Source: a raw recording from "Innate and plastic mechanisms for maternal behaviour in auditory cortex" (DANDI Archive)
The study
Isolated mouse pups emit ultrasonic distress calls, and virgin females can come to retrieve them while co-housed with a mother and litter. The authors image calcium in excitatory or inhibitory neurons of female auditory cortex during tones, recorded pup calls and tempo-morphed calls, to ask how much call sensitivity is innate and how experience and oxytocin shape it.

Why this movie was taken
It belongs to a series following co-housed virgins from baseline to 24 h after first retrieval. This is mouse NV25 (C57BL/6), 24 h after first retrieval, imaged in vivo by two-photon. The single grey panel shows a calcium indicator (type not recorded) in inhibitory neurons; a cell brightens as calcium rises with firing. Calls with changed intervals between syllables were played, but sound times are not stored, so brightening cannot be tied to a sound. The clip is an excerpt (raw frames 1333-1566 of 2020), 59.14 s at about 3.9 frames per second. A 3-frame (0.8 s) running mean and slight smoothing blur fast changes. Contrast is fixed; motion and bleaching are uncorrected; no scale; orientation may be rotated or mirrored.

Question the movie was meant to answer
Do inhibitory neurons change their calcium signal while morphed pup calls are played, and if so, which cells and when?

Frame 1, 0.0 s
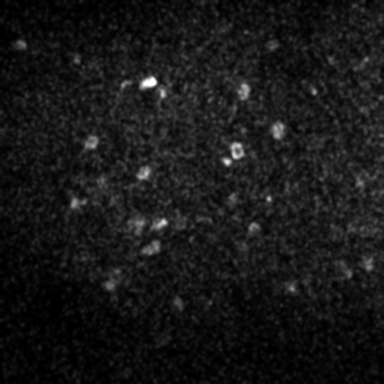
The cells here are inhibitory interneurons in the auditory cortex of a living virgin female, one day after she first retrieved a pup. In cortex generally, such neurons release GABA onto pyramidal cells and onto each other, limiting how strongly and how long the network responds to sound. Earlier work found that oxytocin transiently weakens this inhibition, after which inhibition comes to match call-evoked excitation. Changing the intervals between syllables probes how tightly these cells are tuned to call rhythm. When they fire, calcium enters through voltage-gated channels, so indicator brightness follows spiking with a lag.

About two dozen labelled somata lie scattered through unlabelled or dim tissue, as expected for a minority population. A neuron near the middle shows a bright cytoplasmic rim around a dark nucleus, so its indicator is largely excluded from the nucleus, as in a healthy expressing cell; a small bright body, a second soma or process, sits against it. The brightest neuron, above and to its left, looks filled. It may be firing, but strong expression, indicator in the nucleus or a focal plane that misses the nucleus could look the same. Fine neurite-like segments lie near a few somata. One frame gives only resting differences between cells; activity will have to show as change within a cell.

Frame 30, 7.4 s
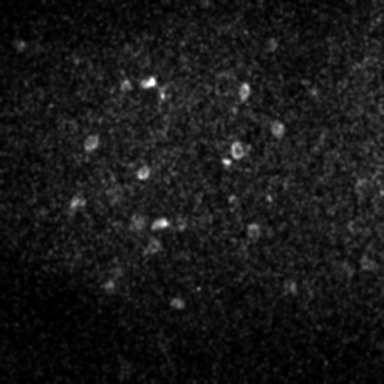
The inhibitory population stays near its resting calcium level, with no shared rise that would suggest many interneurons being recruited together. The brightest neuron remains bright throughout, which fits strong expression or a filled profile better than a brief burst of spikes, although sustained firing is not excluded. The rimmed central neuron also holds steady, its nucleus still dark.

The best candidate for a change is the elongated neuron below and left of centre: it dims until about 3.6 s, then is brighter by 6.1–7.4 s. A faint neuron lower down also fades and returns. Modest spiking could do this, but several somata change outline over the same period, and some show clearer rims by the end, so slight tissue movement through the focal plane is at least as likely. The streak left of the brightest neuron, which I took for a neurite, now looks rounder and is probably a grazed soma.

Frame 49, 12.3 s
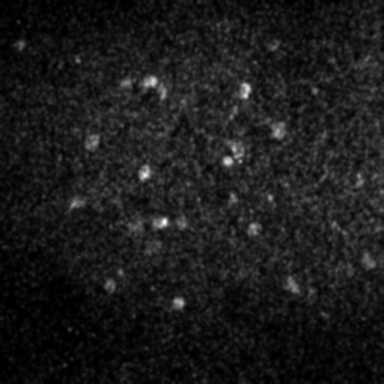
Most inhibitory neurons stay near their resting calcium level until about 11.5 s, with two exceptions. One cell at lower right roughly doubles its signal by 8.2–8.7 s and has largely fallen back by 9.2 s, while the central and upper neurons change little. A few spikes could do this, but the soma is faint. The elongated neuron also climbs at about 8 s and stays up, which fits moderate continued firing.

At 11.8–12.3 s two things probably happen together. The cortex shifts: the rimmed central neuron loses its clean ring and becomes patchy, the brightest neuron dims and broadens, and the cell to its lower right lengthens. Calcium entry would brighten a soma while leaving its outline intact, so these opposite changes suggest new slices through the cells. A thin, probably neuritic, segment also shows below the upper-right neuron.

Over the same half second the tissue between the somata brightens by about a fifth, and the cells near the bottom and at lower right gain signal. Calcium entering many labelled dendrites and axons at once would give such a glow; in striatal cholinergic interneurons it reports their collective spiking (PMC6338468). Here it arrives with the movement, so a shared rise is possible but unproven. The small body beside the central neuron becomes larger and rounder, which favours a second soma.

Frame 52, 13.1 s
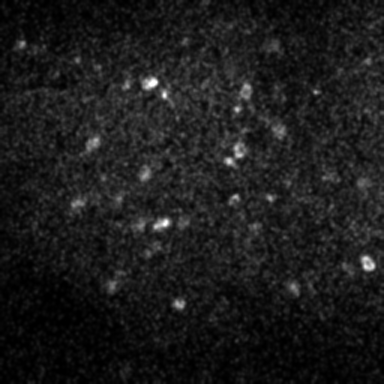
The interneuron at the far lower right probably fires: its signal nearly triples between 12.3 and 13.1 s, from a faint patch to a sharp ring. Its soma was already visible before, and never came near this level through the earlier drift, so exposing its cytoplasmic rim is unlikely to explain the whole gain. Spike-driven calcium entry fits better, with some help from focus; sustained brightness or a decay with a stable outline would settle it.

The cortex is still moving in depth. The central neuron recovers its rim and dark nucleus, the brightest neuron becomes compact and bright again, and its lengthened neighbour shrinks to a small spot. Meanwhile a neuron left of centre and one below and to the right of the central pair fade, which a shared calcium rise alone would not produce.

The diffuse glow between the somata stays raised by roughly a quarter. It may be calcium in many fine inhibitory processes, or tissue at a slightly different depth; the changing outlines prevent a choice. The thin segment below the upper-right neuron is now a compact spot, so it may be an obliquely cut process or a small soma's edge.

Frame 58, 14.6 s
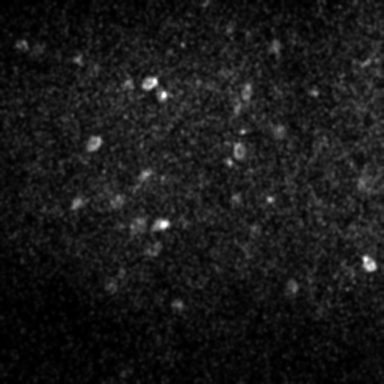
The far lower-right interneuron keeps a raised calcium load, the clearest probable response so far. It holds about three times its earlier brightness from 13.3 to 14.6 s. Its ring becomes lumpy and partly filled, so the slice still changes, yet the brightness hardly moves with those changes. Repeated spiking explains such a plateau better than a single favourable slice.

The small neighbour of the brightest neuron also brightens, about doubling between 12.3 and 13.8–14.3 s before easing back. Firing is possible, but it changes from a streak to a compact body over the same time, so depth may supply much of the gain.

The cortex keeps shifting, so the movement that began at 12.3 s is not over. The neuron at far left opens from a patchy blob into a rim around a dark nucleus by 13.8 s; the central neuron's ring sharpens as its small companion shrinks and a compact spot appears just above. Cells below the central pair and near the bottom fade, and the diffuse glow subsides by 14.6 s. The brightest neuron shows a darker centre, so its filled look came at least partly from focal depth. The neuron between it and the elongated cell narrows and shows a short tail, probably a proximal dendrite.

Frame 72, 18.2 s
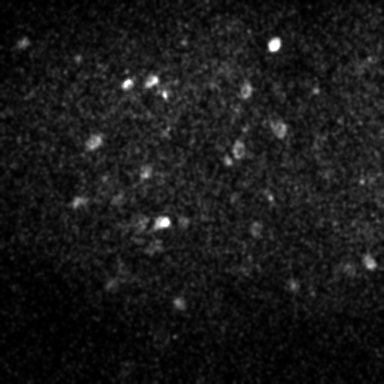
One inhibitory neuron gives the strongest evidence so far for spike-driven calcium entry. The cell near the top, above and to the right of the central neuron, is faint at 15.1 s, brighter by 15.9 s and near display maximum from 16.9 to 18.2 s. Meanwhile the central neuron largely keeps its rim and dark nucleus, so a large depth shift is unlikely to explain so big a gain. The slow climb and plateau suggest a train of spikes rather than a single one.

Other cells join with overlapping timing. The elongated neuron swells in brightness from about 16 s to a high level at 17.7–18.2 s; clipping hides how far it goes. The grazed soma left of the formerly brightest neuron rises mostly between 16.9 and 17.7 s and stays bright, a probable but weaker response.

The far lower-right neuron now clears its calcium. It stays bright to about 16.6 s, then dims through 17.7 s while still showing a clean ring, and blurs only at the end. Loss of signal with the rim in view is what extrusion and buffering would give. Activity is confined to a few cells but partly overlaps, while the neuron to the upper right of the central one opening into a rim shows that depth still drifts.

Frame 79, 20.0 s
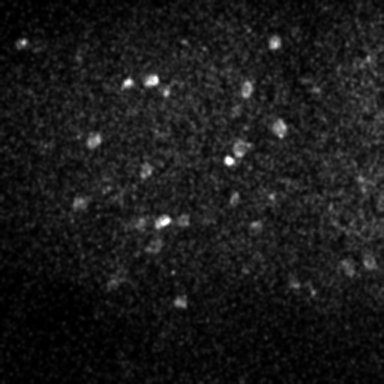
The calcium load in the top neuron now falls, which strengthens the case that it fired: it stays near display maximum until about 18.4 s, then dims steadily to a moderate level by 19.7–20.0 s while remaining a compact soma. A rise, plateau and decline over several seconds fits a spike train followed by calcium extrusion and buffering, although a depth change may hasten the fall. The elongated neuron and the grazed soma begin to decline over the same period, more slowly.

As they decline, the small companion of the central neuron brightens, from faint at 18.4 s to near maximum by 19.5 s. Its gain is already clear at 18.9 s, while the central neuron still has its ring, so spiking is plausible. After that the depth shifts: the central neuron broadens and shows a short process, probably a proximal dendrite, a small soma emerges below it, and the far lower-right neuron dims into a rim as its neighbour appears. Because this companion changed with depth before, its response is only probable. The responses are staggered but overlapping: one group of cells unloads calcium while the companion loads it.

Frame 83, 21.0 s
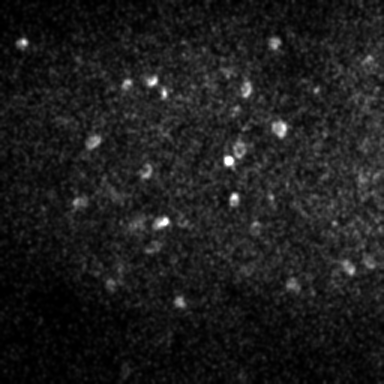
Several inhibitory neurons now rise together, the first sign of shared recruitment. Between 20.5 and 21.0 s the small soma below the central pair about doubles, the neuron to the upper right of the pair brightens, the central neuron's companion climbs further, and cells at lower right and far upper left gain. The tissue between somata brightens too, mainly in the right and lower parts of the field. Such a glow fits calcium entering many fine inhibitory processes at once.

A slice change explains this less well. The top neuron and the rimmed cell above the pair keep their outlines, the central neuron recovers its rim and dark nucleus by 20.5–20.7 s, and the field hardly moves sideways. The small soma below the pair does change from a crescent to a compact body, so depth may add to its gain, but its steep climb with a stable ring beside it favours firing. The companion's brightness also outlasts the return of that ring, so it too probably fired; clipping hides its true size.

The top neuron keeps dimming, consistent with calcium removal, and the grazed soma fades too. A common drive, such as a sound or a change of arousal, could recruit the rising group, but neither is recorded.

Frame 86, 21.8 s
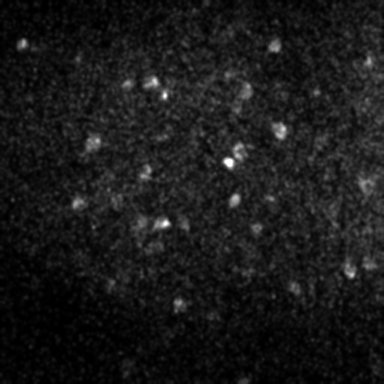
The shared rise peaks at about 21.2 s and starts to fade as a group. The small soma below the pair, the central neuron's companion, the neuron to their upper right and the cell at far upper left are all near their highest level at 21.0–21.2 s, while the neighbour of the far lower-right neuron peaks slightly later. The diffuse glow is strongest at the same moment and has mostly gone by 21.8 s. A brief burst across part of the inhibitory network would give this: calcium enters many somata and processes together and is then cleared.

The cortex also moves as the group fades, mainly after 21.2 s, so some of the loss is a new slice. The rimmed cell directly above the central pair becomes a blurred patch, the neuron left of centre breaks from a rim into fragments, and the formerly brightest neuron dims and spreads, while a soma near the right edge emerges.

The central neuron's companion stays near display maximum through 21.8 s, so continued spiking or slow clearance probably sustains it. The small soma falls from near maximum to moderate by 21.8 s, with its body still compact, as calcium removal would produce.

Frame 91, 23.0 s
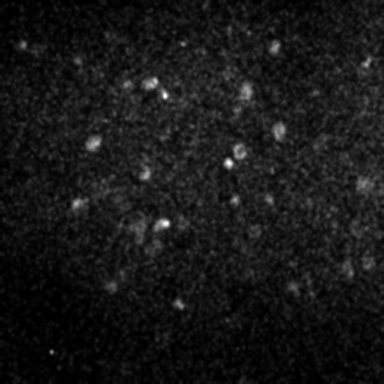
The recruited interneurons clear their calcium together. From 21.8 to 23.0 s the small soma below the central pair, the cell at far upper left, the neighbour of the far lower-right neuron and the neuron to the upper right all lose signal, and the diffuse glow is back near its usual level. The small soma makes the best case: it fades steadily while the central neuron regains its rim and dark nucleus by about 22.3 s and keeps them. It was bright at 21.0 s beside a similarly sharp ring, so extrusion and buffering explain the loss better than depth, and it counts as a strong response although it also shrinks at the end.

The central neuron's companion holds its load longest, staying near display maximum through 22.8 s. Its dimming at 23.0 s may be the first visible decline, but one frame cannot settle that.

The cortex has partly settled: the cell directly above the pair briefly regains a rim, and the one to their upper right opens around its nucleus. The soma near the right edge fades at the same time, and depth may contribute there.

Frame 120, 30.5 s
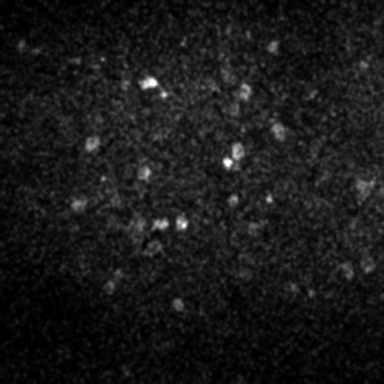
The rimmed interneuron directly above the central pair probably fires a spike train. It brightens from 23.0 s to a peak around 26.6 s, then fades to a moderate rim by 30.5 s, while the central neuron keeps its ring nearly throughout. Stepwise calcium entry followed by clearance fits this better than depth drift, although its outline also sharpens.

The central neuron's companion stays bright until 25.6 s, so its dimming at 23.0 s was not the start of its decline. It falls clearly by 26.6 s, then recovers by 29.2 s and is near maximum at 30.5 s, which suggests renewed spiking, with a change of slice possible.

The elongated neuron keeps losing signal, falling by over a third between 23 and 28.7 s. Its slow fall, begun around 19 s, may be calcium removal after long firing, but steady drift could do the same.

The strongest new rise is in the soma just right of it: faint through 29.2 s, it is bright by 30.5 s. Abrupt calcium entry is likely, but the elongated neuron splits into two lobes and the neuron left of centre loses its rim at the same time, so depth may contribute. With the shared rise over, responses are sparse and staggered again.

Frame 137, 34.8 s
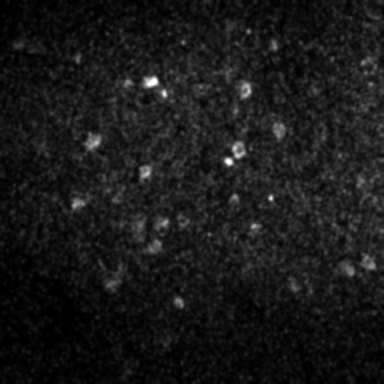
The interneuron just right of the elongated neuron probably clears calcium after a brief spike burst. It falls steeply by 31.2 s, is faint by 32.0 s and stays low. At 34.8 s it shows a dim rim around a dark nucleus, so the plane still crosses the soma and the lost signal is not simply the cell leaving focus, though its changing outline means depth contributes.

The central neuron's companion shrinks and dims by 32.8–33.3 s, just as its neighbour's ring is sharpest, a thin process shows below the cell above the pair and the cell near the bottom fades; these changes largely reverse by 34.1 s. That points to a brief shift in depth, so the renewed spiking I suggested at 30.5 s is now less secure.

At lower left, a soma shows two diverging thin processes at 34.8 s, probably dendrites brought into the plane. No shared recruitment appears.

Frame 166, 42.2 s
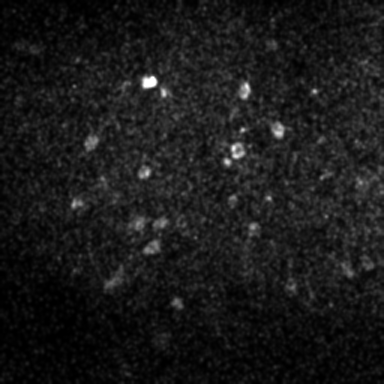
The interneuron near the bottom fires what is probably a short spike burst, one of the clearest responses so far. It begins to gain at about 36 s, is modest through 37.4 s, jumps to near display maximum by 38.4 s, then declines through 39.7 and 41.0 s to a dim soma at 42.2 s. A fast rise and slower fall fit calcium entry followed by extrusion and buffering. The central neuron keeps its rim and dark nucleus throughout, and at about 34 s, when the rest of the field looked almost the same, this soma was less than half as bright, so depth explains little of it.

At 36.3–36.8 s, just before, the soma right of the elongated neuron about doubles and the central neuron's companion brightens by roughly half, with a slight glow in the lower tissue. Brief firing in a few cells is probable, as their outlines hold.

The companion then shrinks and dims by 42.2 s as a compact spot appears above the ring. A new slice or calcium clearance could cause this. The neuron to their upper right gradually gains a brighter rim and the cell below the elongated neuron brightens slowly, while the lower-right pair fades and the lower-left soma no longer shows two diverging processes; slow drift explains this mixture better than shared recruitment.

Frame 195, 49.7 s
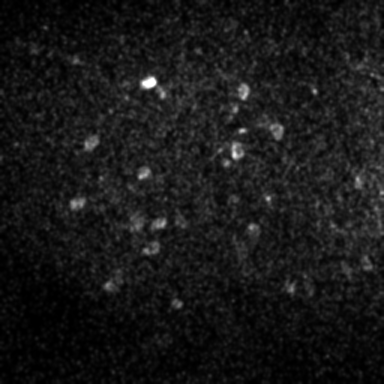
One inhibitory neuron gives a distinct rise and decay: the cell just below the elongated neuron. It gains from about 46 s, peaks at 47.3 s at roughly twice its brightness of two seconds before, and is back near that level by 49.4 s. Its cytoplasmic rim brightens along with a very bright spot at one pole, while the central and brightest neurons keep their outlines. A spike burst with calcium entry in the soma and a proximal dendrite fits this, although the polar spot may partly be a process entering the plane. The cell near the bottom stays dim throughout, so it does not visibly fire again.

A small depth shift comes just before. The neuron to the upper right of the central pair loses signal by about 46.1 s, then shows a moderate rim around a dark nucleus at 49.7 s; the rimmed cell above the pair dims and partly recovers at a similar time, and the neuron left of centre turns patchy and recovers.

The central neuron's companion stays small and dims further by 49.7 s. The compact spot above the ring fades around 46–47 s without the companion regaining its earlier brightness, so the two do not simply alternate with depth, and calcium clearance is plausible for the companion. A faint process beside the ring, possibly a dendrite, fits continued slight drift.

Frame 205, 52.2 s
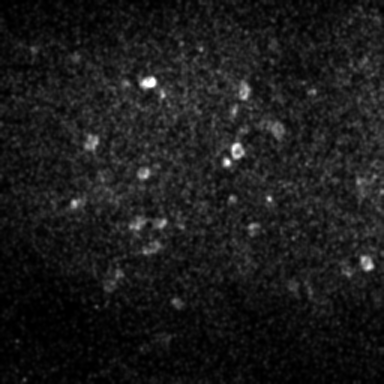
The far lower-right interneuron probably begins a new spike burst, the clearest rise in this interval. It stays dim through 51.5 s, gains signal by 51.7 s and is bright by 52.2 s, at about three times its level, while the central neuron keeps its rim and dark nucleus and the lower-right cell's closest neighbour does not brighten with it. When the rest of the field looked much the same at about 33 and 45 s, this cell was dim, so calcium entry explains the gain better than depth. Its decay is not yet visible.

The central neuron's companion also brightens, but unevenly: up by 50.9 s, down at 51.5 s, then near maximum at 52.2 s. Its neighbour's ring hardly changes, so renewed spiking is plausible, with small depth shifts possible. The upper tissue brightens slightly at the same time, but few somata join it, so shared recruitment is not clear. The neuron to the upper right of the pair loses its clear rim as a patch appears beside it, which supports continuing drift.

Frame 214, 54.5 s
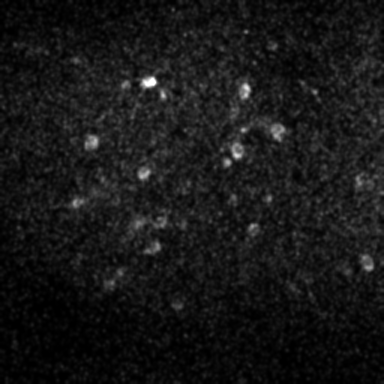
The far lower-right interneuron probably clears the calcium from its burst, supplying the decay missing at 52.2 s. It stays bright to about 52.7 s, dims by 53.5 s and holds a moderate rim around a darker nucleus to 54.5 s. The plane still crosses its soma, so calcium extrusion and buffering explain the loss better than the cell leaving focus, although its changing profile means depth may contribute.

The central neuron's companion also falls, in two steps, by 53.5 s and again after 54.0 s, but its cause is less certain. A thin process beside the ring and a faint soma at left both appear around 52.7–53.3 s and then fade, which suggests a brief change of slice. The spot above the ring lengthens by 53.8 s, and a faint arc joins it toward the upper-right neuron as that cell regains its rim. The spot is therefore probably a dendrite of that neuron, entering the plane with depth. No shared recruitment appears.

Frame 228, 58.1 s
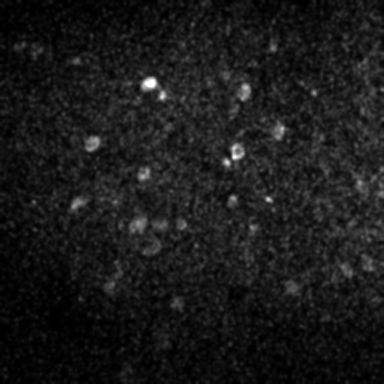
The interneurons are quiet for most of this interval, and slight movement of the cortex in depth probably explains most changes until about 57.6 s. The central neuron's companion shows it: it is moderately bright at 56.8 s and almost gone at 57.6 s, as its neighbour's ring narrows and then reopens. The diffuse glow is at its lowest around 55.3 s, so fine inhibitory processes carry little calcium then, or the plane lies in dimmer tissue.

At 58.1 s a change begins. The companion more than doubles within half a second, the small soma below the central pair about doubles, and the lower and right tissue brightens with them. One more rise in the companion could be a returning slice, but several cells and the glow gaining together also fit the start of a shared response; its further course would help decide.

The far lower-right interneuron keeps fading, from a clear rim at 55.0 s to a dim patch by 58.1 s. Calcium removal may contribute, but its neighbour emerges from 56.3 s and another soma appears nearby, so depth has a larger share than I gave it at 54.5 s. The grazed soma beside the brightest neuron also disappears.

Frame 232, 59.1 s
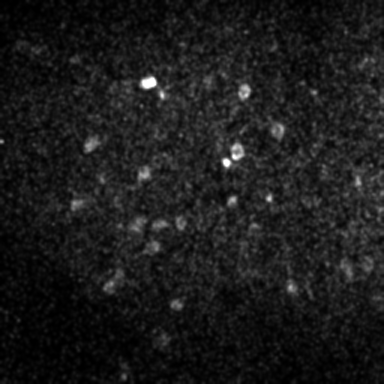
Part of the inhibitory population probably rises together as the clip ends. The lower tissue brightens by nearly half and the right side by about a third compared with half a second before this interval. Several somata gain with it: the central neuron's companion reaches display maximum by about 58.6 s and holds there, the small soma below the pair rises a little further before levelling off, and the soma right of the elongated neuron, a sharpening soma at lower right and the cell near the bottom all brighten. The central neuron keeps its ring and the field hardly moves sideways, so calcium entry into many cells and processes is plausible.

Slight movement in depth also contributes. The cells above and to the upper right of the central pair open into clearer rims around dark nuclei, a rimmed neuron at left turns into a patchy blob, and thin processes, probably dendrites, appear at lower right. The clip ends before any decay, so this event is less secure than the similar one at 21 s.

Over the clip, probable single-cell responses include the far lower-right neuron from 13 s, the top neuron around 17 s and the cell near the bottom at 38.4 s, with one brief shared rise at 21 s. Without sound times, none can be assigned to a call.

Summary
Inhibitory interneurons in auditory cortex release GABA onto pyramidal cells and onto each other, which limits responses to sound. Their spikes admit calcium, so a firing cell should brighten and then fade as calcium is cleared.

Most probable responses in this minute were staggered and confined to single cells. The far lower-right cell tripled at 12.3–13.3 s, stayed bright to about 16.6 s, declined by 19 s and fired again at 52.2 s. The top neuron reached a plateau at 16.9–18.4 s and declined by 20 s, overlapping rises in the elongated neuron and the grazed soma near 18 s. Later came the rimmed cell above the central pair (26.6 s), the soma right of the elongated neuron (30.5 s), the cell near the bottom (38.4 s) and the cell below the elongated neuron (47.3 s).

One brief event was shared. At 20.7–21.5 s at least six cells rose together, strongest in the small soma below the central pair, and the tissue between somata brightened by about a quarter in the right and lower field. Most outlines stayed stable, so a real burst across part of the network is likely. Similar glows at 12.3–14 s and from 58 s came with changing outlines and are less secure.

The cortex also moved, by small sideways shifts and probably slow drift in depth. Many changes, especially in the central neuron's companion, remain uncertain.

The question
The movie answers this partly. Some inhibitory neurons probably changed their calcium. The best cases are the top neuron (15–20 s), the far lower-right cell (12.3–19 s and 51.7–53.5 s), the cell near the bottom (36–42.2 s) and the small soma below the pair (20.5–23 s). When the rest of the field looked most alike at other times, each was less than half as bright as at its peak. That match is good at 38.4 and 52.2 s and looser before 22 s. About half of the labelled cells gave no convincing response.

Whether pup calls or their altered rhythm caused any response is not answered, because sound times are missing. Spontaneous firing or movement-related activity would fit equally well.

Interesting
The shared rise at 21 s could be a network response to one sound. In another recording of this mouse on the same kind of day, a similar glow with about a third of cells brightening came with almost no sideways movement, and such glows also occurred before retrieval, so they need not depend on retrieval. In striatal cholinergic interneurons the glow between somata reports collective spiking (PMC6338468). Sounds were played in both other recordings, so a silent control and sound timestamps are needed.

The brightest neuron looks filled at 0.0, 49.7 and 59.1 s but shows a darker centre at 14.6 s. It dims until about 22 s, then more than doubles by 45 s as the central neuron also brightens and the elongated one fades. Slow drift is the likely cause, but a slow change in tonic firing is possible. A depth stack and a static red marker would separate these, and subtype staining could show whether it is a parvalbumin cell.

Cortical displacement may accompany running or arousal, which alter interneuron firing in auditory cortex in other work (PMC10216262). Here movement is fairly secure, but its behavioural cause is a guess. Synchronised running and pupil recordings, with depth-corrected imaging, would show whether the bursts follow behaviour or sound.

